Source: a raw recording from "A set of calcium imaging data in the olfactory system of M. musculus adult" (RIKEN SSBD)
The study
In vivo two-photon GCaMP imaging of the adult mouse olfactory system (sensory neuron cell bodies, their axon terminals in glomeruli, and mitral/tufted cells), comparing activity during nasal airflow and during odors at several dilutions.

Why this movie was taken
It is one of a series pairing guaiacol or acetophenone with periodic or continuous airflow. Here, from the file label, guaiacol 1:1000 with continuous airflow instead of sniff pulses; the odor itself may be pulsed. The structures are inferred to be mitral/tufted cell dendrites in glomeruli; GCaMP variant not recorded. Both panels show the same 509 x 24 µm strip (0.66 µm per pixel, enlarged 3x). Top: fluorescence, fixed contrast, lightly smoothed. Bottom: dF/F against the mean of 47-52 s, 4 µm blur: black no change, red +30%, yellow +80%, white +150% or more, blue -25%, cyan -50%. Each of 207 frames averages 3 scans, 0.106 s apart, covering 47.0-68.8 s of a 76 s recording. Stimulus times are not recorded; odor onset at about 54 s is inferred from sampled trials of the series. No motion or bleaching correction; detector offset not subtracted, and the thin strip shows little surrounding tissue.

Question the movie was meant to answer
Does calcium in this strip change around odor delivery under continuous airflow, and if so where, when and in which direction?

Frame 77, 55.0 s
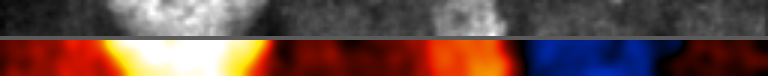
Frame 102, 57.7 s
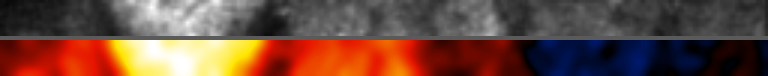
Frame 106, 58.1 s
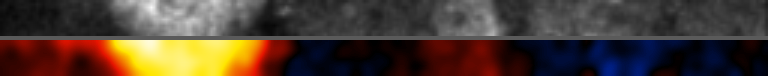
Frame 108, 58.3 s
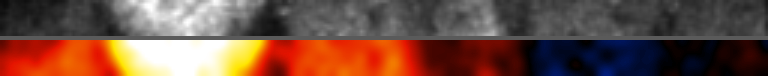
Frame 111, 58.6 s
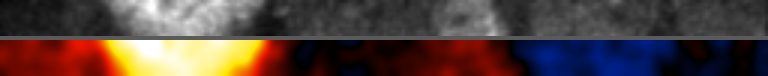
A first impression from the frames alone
Sharply bounded suppression switches on and off with every odor cycle. Seen: calcium falls by about 9-12% across one whole glomerulus while the strongest glomerulus is high, and is near zero at 58.7-58.9 s and 60.0 s, when that glomerulus is at its trough. It stays low after the mid-strip glomerulus has gone silent (58.6, 59.8, 60.4 s). Inference: this glomerulus must have resting calcium to lose and regain within about 0.1-0.2 s, so the inhibition or loss of input is brief and renewed each cycle. The strongest glomerulus is a better-timed candidate source than the mid-strip one, although it lies farther away with two glomeruli between, which would require long-range lateral inhibition. A pulsed drop in the glomerulus's own sensory input fits equally well.

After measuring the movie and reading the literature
Odor-suppressed glomerulus pulses in antiphase with excited neighbor
In two of two matching recordings, one patch of the mouse olfactory bulb dims when a smell is pulsed into the nose and partly brightens between the peaks of its most excited neighbor, but the dimming is a lasting drop with a growing rhythm on top, not a clean on-off switch, and what causes it was not tested.

The cause could not be tested: no glutamate, sensory-terminal or silencing data exist here, and axial motion and blood flow have no direct measure. What follows is mostly description of one glomerulus, presumably in one animal.

Mitral and tufted cells have resting activity, so an odor can lower calcium in a glomerulus. In 2 of 2 guaiacol/continuous trials, one glomerulus about 80 µm wide drops by about 20% on the linearised display scale (about 12% on the colour scale) while its right neighbor does not. It also oscillates at the 0.596 s odor cycle by 6-7%, several times its pre-odor level, dipping 0.06 s after the strongest glomerulus peaks.

"Switches on and off with every cycle" fails. At the strong glomerulus's troughs it is within two standard deviations of baseline in only 5 of 9 and 2 of 9 cycles. The floor stays near -20% throughout; only the maxima grow. That growth exceeds what a constant ripple, sampled and averaged as here, would give (p = 0.001 and 0.004). A residue outlasts the odor by more than a second.

Two mechanisms fit about equally. The inhibition or input loss may be renewed by each pulse and relieved between pulses. Or a small late excitation may ride on a steady suppression. The second gained weight on rechecking: the guaiacol maxima come 0.094-0.097 s into the odor-onset clock, close to the 0.065 s at which acetophenone excites this same glomerulus.

The strongest glomerulus is not required. With acetophenone the suppressed glomerulus first dips to -24% while the strong one is itself below baseline, and the left-edge trace predicts it better. Onset order is split: 85 speaks against the strong one as source, 86 allows it. A shared odor clock means phase cannot identify a cause.

With airflow alone this glomerulus already runs late, 0.450 s after mid-strip in 87 and 0.421 s in 84, and the guaiacol pulses reproduce that lag. Ring and right do not keep theirs, so this is no general rule. Lateral motion, light bleed and averaging are unlikely sources.

The source paper, probably Iwata et al. 2017, could not be read. The nearest opened work shows inhalation-locked suppression in single mitral and tufted cells, including with clean air, and another finds suppression nearly always matched by reduced glutamate input. What is left as new is modest: a whole glomerulus, pulsed odor under steady flow, and a constant floor with growing maxima.

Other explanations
A. Late excitation on steady suppression: about 45%, equal to the pulse-renewed account; evidence above. Against: no maximum clearly exceeds baseline, and post-odor residue is similar to the late maxima.
B. The strongest glomerulus laterally drives it: about 10%, inside account (i). For: lag 0.06 s, r about -0.73, and 86 onset order. Against: 82, 85 onset order, and strong-glomerulus troughs stay at +153 to +195% while the suppressed value there rises from -18 to +3.7% in 86 and -21.8 to -2.6% in 85. Adaptation of inhibition could rescue it.
C. Valve or pressure pulses: about 5%. For: its phase after mid-strip (0.45-0.47 s) equals its airflow-only phase in 87 (0.450 ± 0.007 s). Against: right (13%) and ring (29%), strongly airflow-driven in 87, show only 2-5% and 5-16% across the two guaiacol/continuous trials.
D. Motion, optics, detector, blood flow: under 5%. Against: locality, sign, 0.6 s rhythm, tiny lateral shifts, acetophenone excitation in the same place. Axial motion and blood flow untested.
E. Averaging: each frame is a 3-scan mean, 0.106 s. It attenuates a 0.6 s ripple by only 5% and in simulation does not create the growth. Sampling at 5.6 frames per cycle does add cycle-to-cycle scatter, so single near-zero frames should not be over-read. The strip is raw in space apart from smoothing; no projection was involved. Its thinness hides possible sources.

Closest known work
NEAREST: PMC6597857 (opened, passages): inhalation-linked phasic suppression in GCaMP6f mitral and tufted cells, 8 of 93 mitral and 5 of 240 superficial tufted cell-odor responses, also with clean air (Fig 4 by caption). Same: cycle-locked loss of ongoing calcium. Left as new: whole-glomerulus level, pulsed odor under continuous flow, constant floor with growing maxima.
PMC8059884 (opened, passages): suppressive mitral/tufted calcium nearly always with suppressed glutamate input. Same: glomerular suppression; favours input loss. Differs: no such antiphase pulse pattern in the passages read.
PMC11908152 (opened, passages): mitral/tufted glomerular suppression growing with excitation, modelled as interglomerular inhibition. Differs: concentration series, no cycle phase in the passages read.
PMC7378796 (opened, passages): sniff-locking of inputs and outputs. Differs: breathing, not odor pulses.
PMC7335155 (opened, passages): mixture antagonism in sensory neurons; only relevant to input loss.
PMC6367436 (not opened, abstract only): lateral inhibition from a few unorganized glomeruli.

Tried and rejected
Rejected: lateral motion; optical bleed and detector undershoot; averaging as the source of the growing ripple; strong glomerulus as best predictor.
Results that went against my reading: 8 of 9 trough-over-peak cycles is matched by one pre-odor pseudo-cycle offset in 86; only 5 of 9 and 3 of 9 cycles rise beyond 2 SD of a difference; 0 of 9 in 87. The guaiacol maxima coincide with the acetophenone excitation phase, which raised rival A from 25 to 45%. The 86 onset order allows the strong glomerulus as source. Fixed phase fails for 2 of 4 other glomeruli checked against mid-strip, ring and right (right is weak, 2-5%); strong and left-edge shift by 0.01-0.06 s. Flanking gapC falls slightly. A rebound above the post-odor level was not consistent. A check's output stopped before acetophenone; rerun in checks.

